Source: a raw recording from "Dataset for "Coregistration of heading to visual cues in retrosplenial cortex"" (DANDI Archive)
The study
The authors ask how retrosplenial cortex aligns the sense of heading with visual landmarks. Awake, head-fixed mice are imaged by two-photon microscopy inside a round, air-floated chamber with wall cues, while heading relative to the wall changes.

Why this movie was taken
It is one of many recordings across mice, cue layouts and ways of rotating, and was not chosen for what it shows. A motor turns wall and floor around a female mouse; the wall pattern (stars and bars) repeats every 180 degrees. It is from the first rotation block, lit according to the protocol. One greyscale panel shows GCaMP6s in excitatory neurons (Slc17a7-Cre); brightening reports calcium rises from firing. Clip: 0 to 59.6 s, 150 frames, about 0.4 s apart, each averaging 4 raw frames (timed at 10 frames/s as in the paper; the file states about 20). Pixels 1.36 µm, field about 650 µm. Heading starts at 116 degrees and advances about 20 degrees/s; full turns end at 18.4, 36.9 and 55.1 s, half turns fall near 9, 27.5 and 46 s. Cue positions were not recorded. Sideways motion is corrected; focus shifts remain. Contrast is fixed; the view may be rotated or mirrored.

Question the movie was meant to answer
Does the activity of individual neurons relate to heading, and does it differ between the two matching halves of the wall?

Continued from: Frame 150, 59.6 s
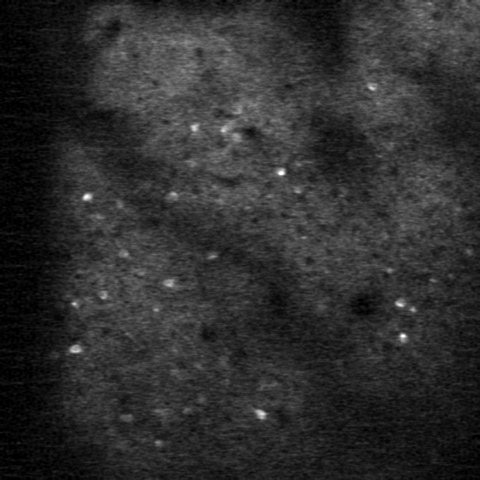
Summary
Excitatory neurons in retrosplenial cortex fire sparsely and in changing combinations, and GCaMP6s turns each burst into a calcium signal lasting a second or more. As the chamber turned about three times, roughly 10 to 45 somata stood out at once, and membership kept shifting. Activity came in waves: the largest, with about 40 or more cells, peaked near 5.6-8.8, 28.4, 45.6 and 52.4 s, and smaller ones at 24.4, 36.8 and 42.4 s. From about 24 s on, part of a common core joined most waves, while other cells appeared in only one or two; the small central somata of 5.6-10 s stayed dark through the waves at 24.4 and 42.4 s, and one of them fired again near 53 s. A few cells stayed lit across many headings. Landmark and rotation signals probably help shape these ensembles, as other work on this area suggests, but spontaneous firing, arousal or movement fit the waves as well. Lulls fell at many headings. The neuropil brightens and dims with the population, yet vessel shadows and fine background structure stay about equally sharp, so focus is not the main cause; changes in overall brightness exaggerate shared rises and falls. A slower change in neuropil pattern at about 6-12 s, partly repeated near 52-55 s, may reflect activity or a small depth shift.

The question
Not clearly for either part. Following each cell across the three turns, no more cells repeated their time course from turn to turn than chance allows once shared waves are removed, and half-turn repeats were equally rare; artificial tuned cells of comparable strength are mostly found by the same test, and in a faster, six-turn recording of this mouse about 21% of cells pass, against at most about 15% by chance. Some observations do fit heading: 9 of 13 neurons switching on at 42.4 s also did so one turn earlier, at 24.4 s, and the number of active cells was high near 290-315 degrees on all three turns (8.8, 28.4 and 46.0 s). But the 24.4 and 42.4 s cells also joined other waves, the cells in the 8.8 and 28.4 s peaks differed, and the equally large 52.4 s wave came at about 64 degrees. The right cell of the central pair, beside the small vascular spot, switched on near 19, 26, 31.6, 45 and 52 s, at no fixed heading or view. Preference for one half of the wall is therefore undecided: three turns, slow decay and unknown cue positions are too little, and traces over many turns are needed.

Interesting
1. The set active at the starting heading differs between turns. At 18.4 s only 4 of 10 active somata had been active at 0 s, near chance, but at 37.2 s 12 of 16 had, against about five by chance. This could mean changing arousal, drift or chance recurrence. I am sure of the difference, not its cause; tracking cells over many turns with pupil and locomotion records would test it.

2. Neighbours swap activity. In the central pair, the right cell dominates at 37.6 s and the left at 43.2 s, after both were bright at 0.0 s. Different inputs or local inhibition could do this. The swap is clear and too selective for focus alone; trace correlations, then silencing interneurons, could separate the causes.

3. Some neurons seem tied to a population state instead of a heading. A small central soma and a soma at the field's edge fire during 6-12 s and again near 53 s, and the central one stays dark at intermediate passes of the same heading and view, while the neuropil pattern also partly returns. Arousal or movement could recruit them, or a shift of a few micrometres in depth could favour them. I am unsure which; recording movement and imaging a calcium-insensitive fluorophore or several depths would distinguish them.

